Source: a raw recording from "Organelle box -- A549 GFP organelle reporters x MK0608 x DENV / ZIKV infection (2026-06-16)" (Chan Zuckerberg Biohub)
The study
Live A549 human lung adenocarcinoma cells, each well carrying one GFP organelle marker and one mCherry virus reporter, were imaged with or without dengue or Zika virus, in MK-0608 (a chemical inhibitor of viral genome replication) or its solvent DMSO.

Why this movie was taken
It is one of 16 fields of the dengue plus 30 µM MK-0608 condition, not chosen for what it shows; companion wells are dengue with DMSO and uninfected with either. Top left: GFP-G3BP1, a stress granule marker. Top right: label-free phase, one plane. Bottom left: mCherry pAL40, the dengue infection sensor; from general knowledge, such sensors are anchored in the endoplasmic reticulum and move into the nucleus once the viral protease cuts them. Bottom right: merge, GFP green, mCherry magenta. Four frames, at 0, 6, 12 and 18 h; filming began a few hours after virus was added, dose not given. 0.353 µm per pixel. GFP is a maximum projection that may not span the cells' whole depth. Gamma 0.7, fixed contrast; the brightest parts can saturate. No bleaching, drift or focus correction. Cells can move, divide or detach unseen between frames.

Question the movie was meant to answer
With virus and MK-0608 both present, do the distributions of the dengue sensor and of G3BP1 change over 18 h, and if so when and in which cells?

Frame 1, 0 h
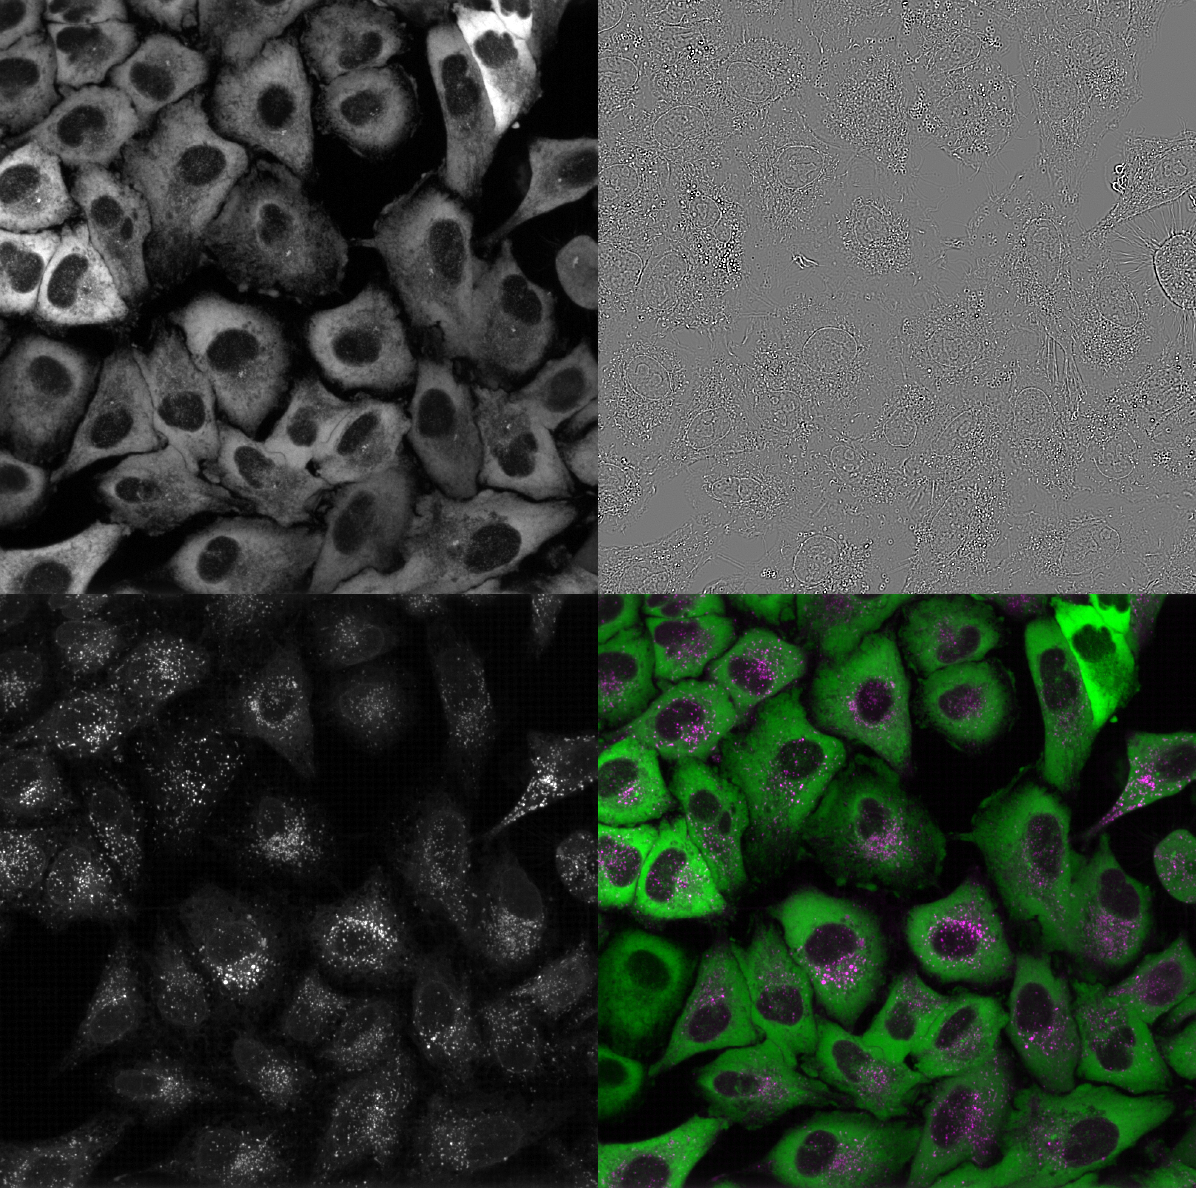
These are A549 lung epithelial cells in a patchy monolayer, carrying two reporters for different steps of a dengue infection. G3BP1 is an RNA-binding protein that is normally dispersed in the cytoplasm. When stress stalls translation, it condenses with untranslated mRNA into stress granules, a response that dengue is known to suppress (PMC5225315). The sensor should stay at the ER until the viral protease NS2B-NS3 cuts it, as in a similar published reporter (PMC9640912). MK-0608, a nucleoside analogue, blocks viral RNA synthesis but not entry or translation of the incoming genome, so a little protease could still be made. The test is whether that is enough to switch the sensor.

At the start the cells look unstressed, with no sign of sensor cleavage. G3BP1 fills the cytoplasm evenly and spares the nuclei, with only sparse tiny specks in some cells, and its level varies from cell to cell. The sensor shows two pools. A dim cytoplasmic haze with a faint rim around many nuclei fits uncut sensor in the ER and nuclear envelope, and bright perinuclear puncta are probably mCherry surviving in lysosomes. Nuclei carry no more than a faint haze, as they also do in uninfected wells. A few cells show almost no sensor and could not report infection. One cell at the field's edge has rounded up on retraction fibres and lost its G3BP1-free nuclear area, so it is probably in mitosis.

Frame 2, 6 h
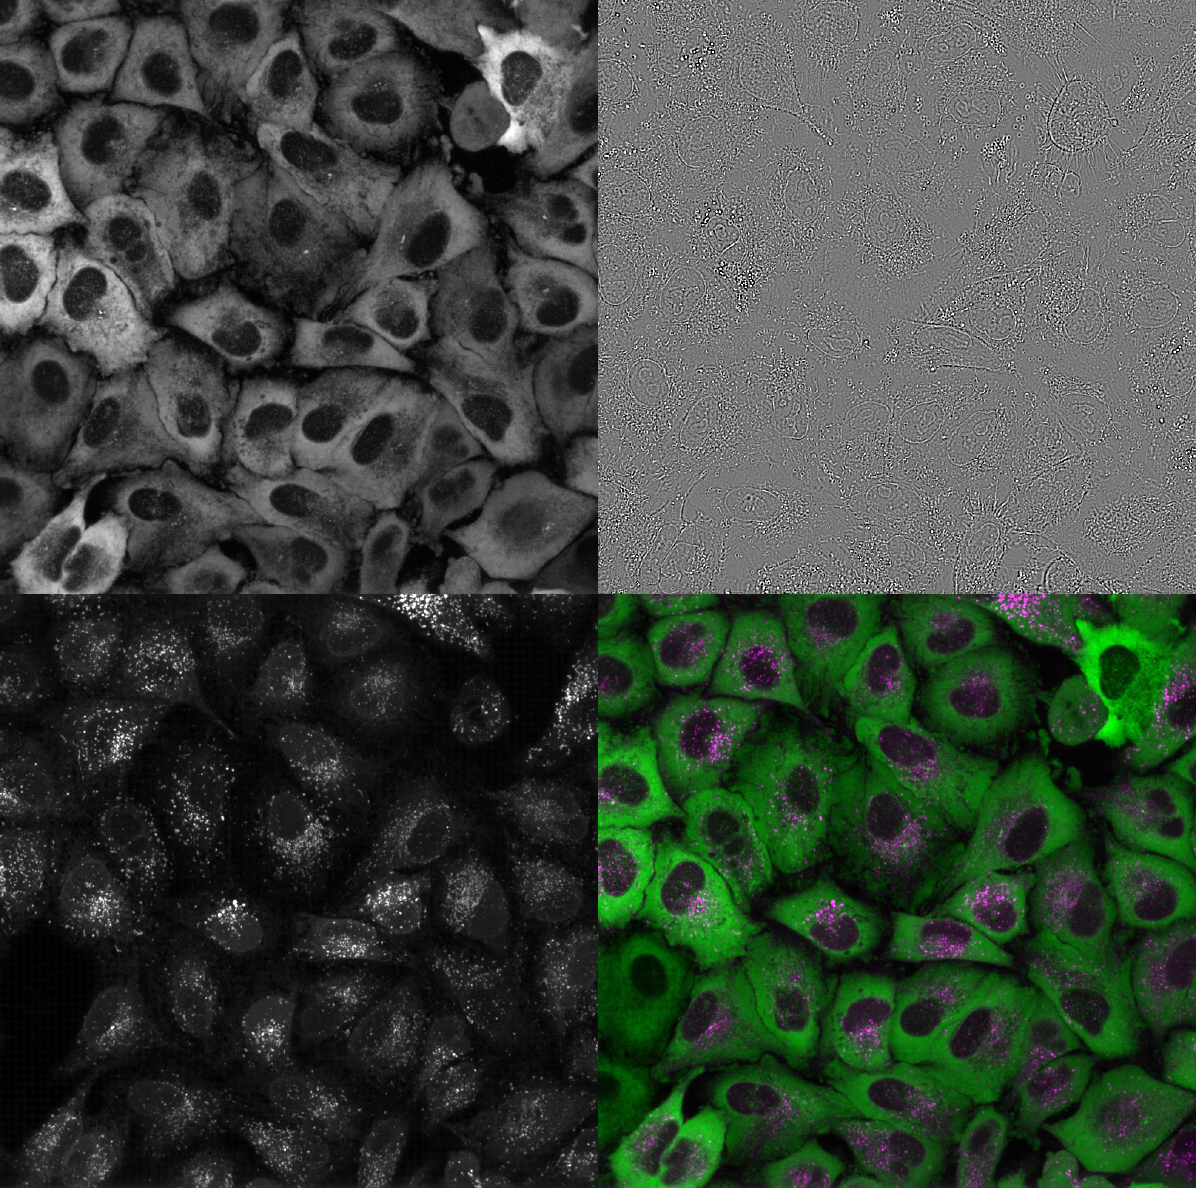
The culture is still growing, and at most a few cells show a first hint of infection. G3BP1 remains evenly spread outside the nuclei, with only the sparse specks seen before, so the cells are not assembling stress granules at this time point. A granule episode between frames could have been missed.

The cells have spread into most of the gaps, and there are more of them. A rounded cell on retraction fibres beside the brightest G3BP1 cell has lost its clear nuclear exclusion, so it is probably in mitosis. Some close pairs may be recent daughters, though six-hour gaps prevent tracing them.

The sensor is still mostly in perinuclear puncta and the dim ER haze. Most nuclei show only the weak signal also seen in uninfected cells, which is baseline leakage or out-of-focus light. Two or three nuclei differ: mCherry fills them evenly to about three times the level of their own surrounding cytoplasm and without a distinct nuclear rim, so sensor cleavage has probably begun there. In an infected field without drug, nearly a third of the measured nuclei pass the same threshold at this time, so the low count here fits MK-0608 slowing the infection rather than an absence of virus.

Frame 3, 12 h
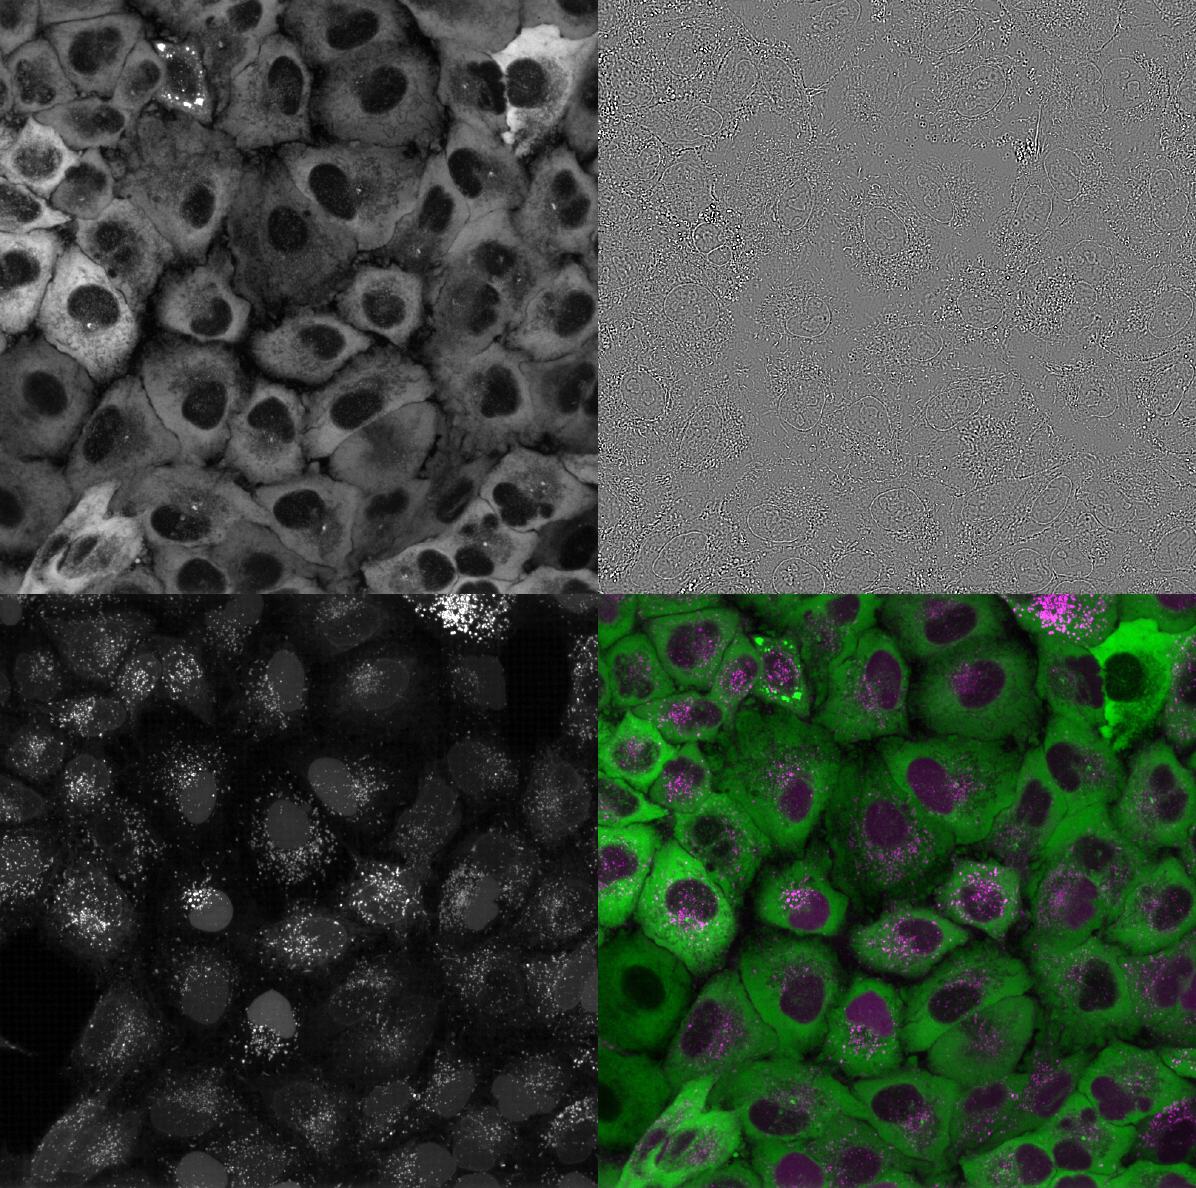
The dengue sensor is moving into the nucleus in a scattered subset of cells, as expected if NS2B-NS3 is cutting it despite MK-0608. About a third of measurable sensor-bearing nuclei now fill evenly with mCherry, a few strongly, others faintly or not at all, while perinuclear puncta persist. In the strongest cells the cytoplasmic haze and nuclear rim fade as the nucleus fills, so the ER pool appears to be supplying the nuclear signal. One strongly positive cell keeps the same indented nucleus it had at 6 h, so nuclear breakdown during division is an unlikely cause there. The two brightest interior nuclei already stood out at 6 h and have roughly doubled in signal, so that was probably early cleavage.

Uninfected cells, with or without the drug, show no such filling at this time, so release depends on the virus. In an infected field without drug about two thirds of measured nuclei have filled, against about a quarter by the same count here and in a second drug-treated field, so MK-0608 appears to delay the process. Protease from incoming genomes or incomplete inhibition could explain what remains.

Sensor-positive cells still keep G3BP1 dispersed, so nuclear entry is not accompanied by visible stress granules. One small cell instead has large, bright G3BP1 clumps and depleted cytoplasm, but no clear nuclear sensor. No such cell appears in the uninfected fields, while several do in the infected field without drug, so a link to infection is likely, though the clumps could be stress granules or aggregates in a failing cell.

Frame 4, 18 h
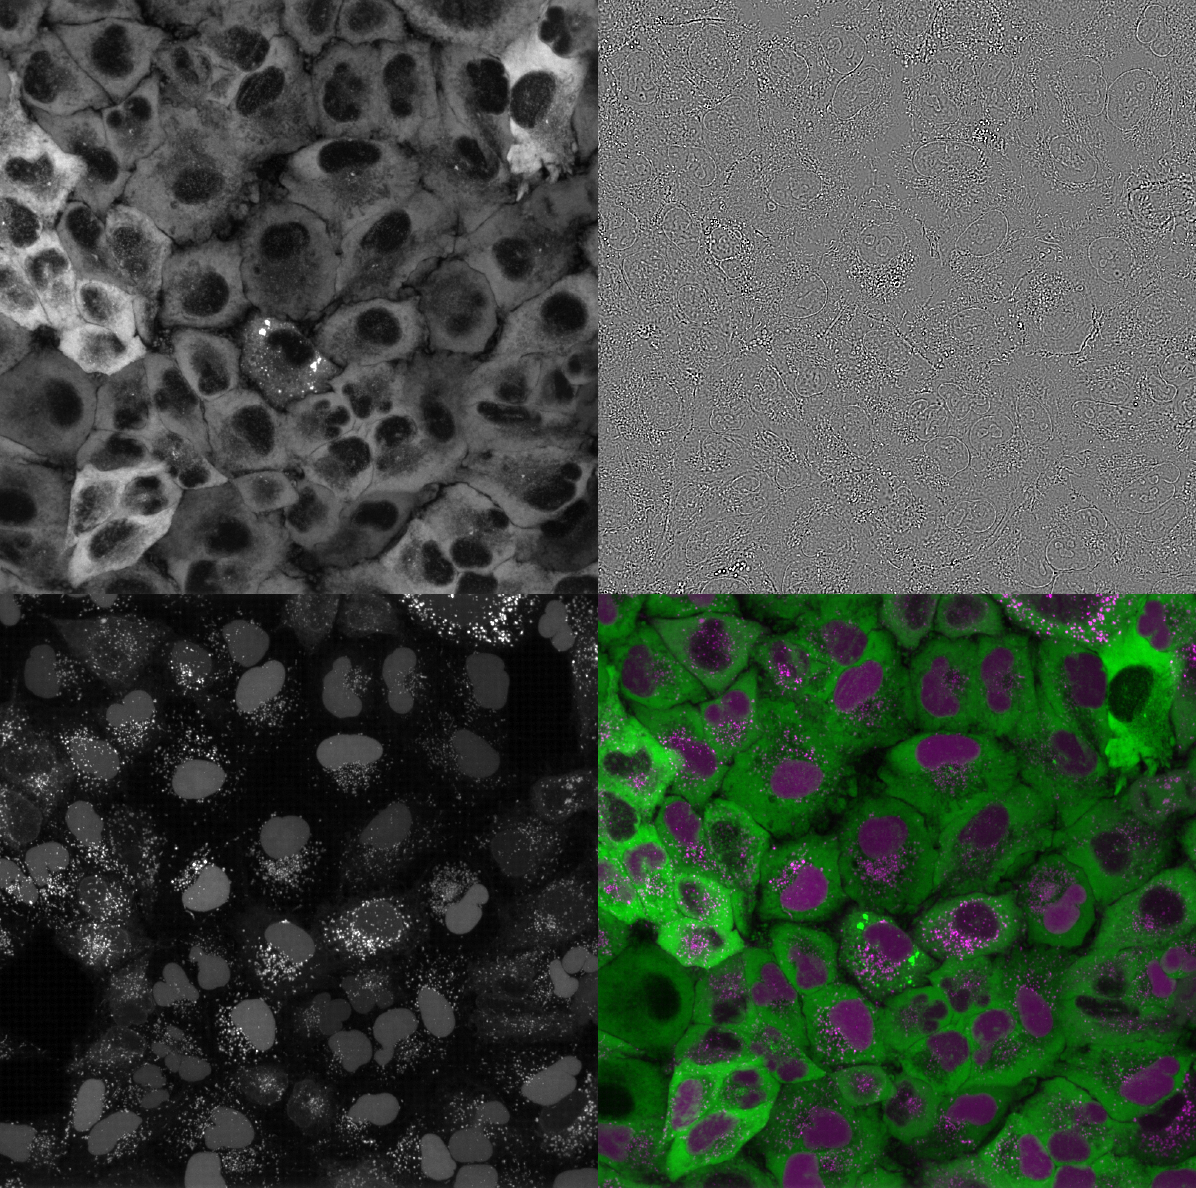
Sensor release has gone from scattered to widespread: by 18 h most sensor-expressing cells, roughly 70% of measurable nuclei, are evenly filled with mCherry. In these converted cells the dim cytoplasmic haze and the nuclear rim have largely gone, leaving only a filled nucleus and puncta. The ER pool therefore seems to have been cut and moved, while the puncta, probably lysosomal, are out of the protease's reach. Positive cells occur throughout the monolayer, so the signal does not look like spread from a few infected neighbours.

Uninfected wells, with drug or solvent, still show essentially no filled nuclei at 18 h, so the release is virus-dependent. Viral protease has probably accumulated despite MK-0608, or low, sustained activity has gradually loaded the nuclei. In an infected field without drug, release is further along, with about 80% of nuclei over the threshold that 60% pass here, and brighter, so MK-0608 probably slows infection without stopping it. A minority of cells with sensor still have faint nuclei, some with bright puncta, so sensor abundance alone does not set the response.

G3BP1 stays dispersed in nearly all converted cells. One cell now combines a sensor-filled nucleus with large G3BP1 clumps and smaller specks, an exception to the earlier separation; these may be stress granules or aggregates. The clumps seen at 12 h are gone from their original site, but dissolution, migration and cell loss cannot be distinguished. The cells continue to crowd together, suggesting ongoing growth, and several have lobed or multiple nuclei, which are as common in the uninfected wells and so need neither virus nor drug.

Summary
These A549 cells report two steps of dengue infection. The sensor should stay at the ER until NS2B-NS3 protease cuts it and lets mCherry enter the nucleus, and G3BP1 should condense if stress stalls translation. At 0 h the cells had dispersed cytoplasmic G3BP1, and mCherry in a dim ER-like haze with nuclear rims plus bright, probably lysosomal puncta. At 6 h two or three nuclei had begun to fill. By 12 h about a third of sensor-bearing nuclei were filled and by 18 h roughly 70%. Converted cells lost the haze and rim but kept the puncta, so the ER pool appears to have moved into the nucleus. Uninfected fields, with drug or solvent, showed essentially no filling, so release depends on the virus. An infected field without drug converted earlier and more strongly, so MK-0608 probably slowed infection but did not stop it. G3BP1 stayed dispersed in nearly every cell. Single cells had large clumps at 12 h and again at 18 h, at different sites. The layer meanwhile became more crowded and stayed largely attached, so sensor release did not coincide with widespread cell loss.

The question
The sensor's distribution changes; G3BP1's largely does not. Nuclear filling starts in a few cells by 6 h, is clear in scattered cells at 12 h and in most sensor-expressing cells at 18 h. By one threshold, 5, 24 and 59% of measured nuclei are filled at those times. A second drug-treated field gives 0, 27 and 59%, an infected field without drug 31, 65 and 82%, and three uninfected fields at most 7, 3 and 3%. That is the pattern of a virus-dependent signal delayed by about 6 h or less, though it rests on one or two fields per infected condition and wells of unequal density. A minority of sensor-bearing nuclei remain faint, and cells with almost no sensor cannot report. G3BP1 clumps appear in one cell at 12 h, without clear nuclear sensor, and in one at 18 h, with it. Similar cells are more numerous in the infected field without drug and were not found in uninfected fields, so the clumps are probably infection-linked. Six-hour gaps could hide transient stress granules.

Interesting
MK-0608 at 30 µM is only 2 to 6 times the 5–15 µM reported to halve replication of several flaviviruses, dengue included (PMC4862633), so partial replication may be what feeds the protease here. Translation of incoming genomes alone is the other possibility. The delay is fairly clear, the source is not. Viral RNA and NS3 measured over time at several drug doses would separate them.

At 18 h a cell with many bright puncta has only a weakly filled nucleus beside the strongly positive cell with G3BP1 clumps. It may hold less protease, or its mCherry may be mostly lysosomal and uncuttable; red fluorescent proteins are known to be cut from their fusion partners and accumulate in lysosomes (PMC10085801). The contrast is clear, the reason uncertain. Staining for NS3, viral RNA and LAMP1 would separate these.

The brightest G3BP1 cells stay free of large clumps, although G3BP1 overexpression alone can drive granules in other work (PMC13036192). The clumping cells look dim, but condensation itself drains the dispersed pool, so their dimness may be a result. A trigger other than dose is likely, with low confidence from two cells. Staining for eIF3 and poly(A) RNA, and cycloheximide, would distinguish stress granules from aggregates.

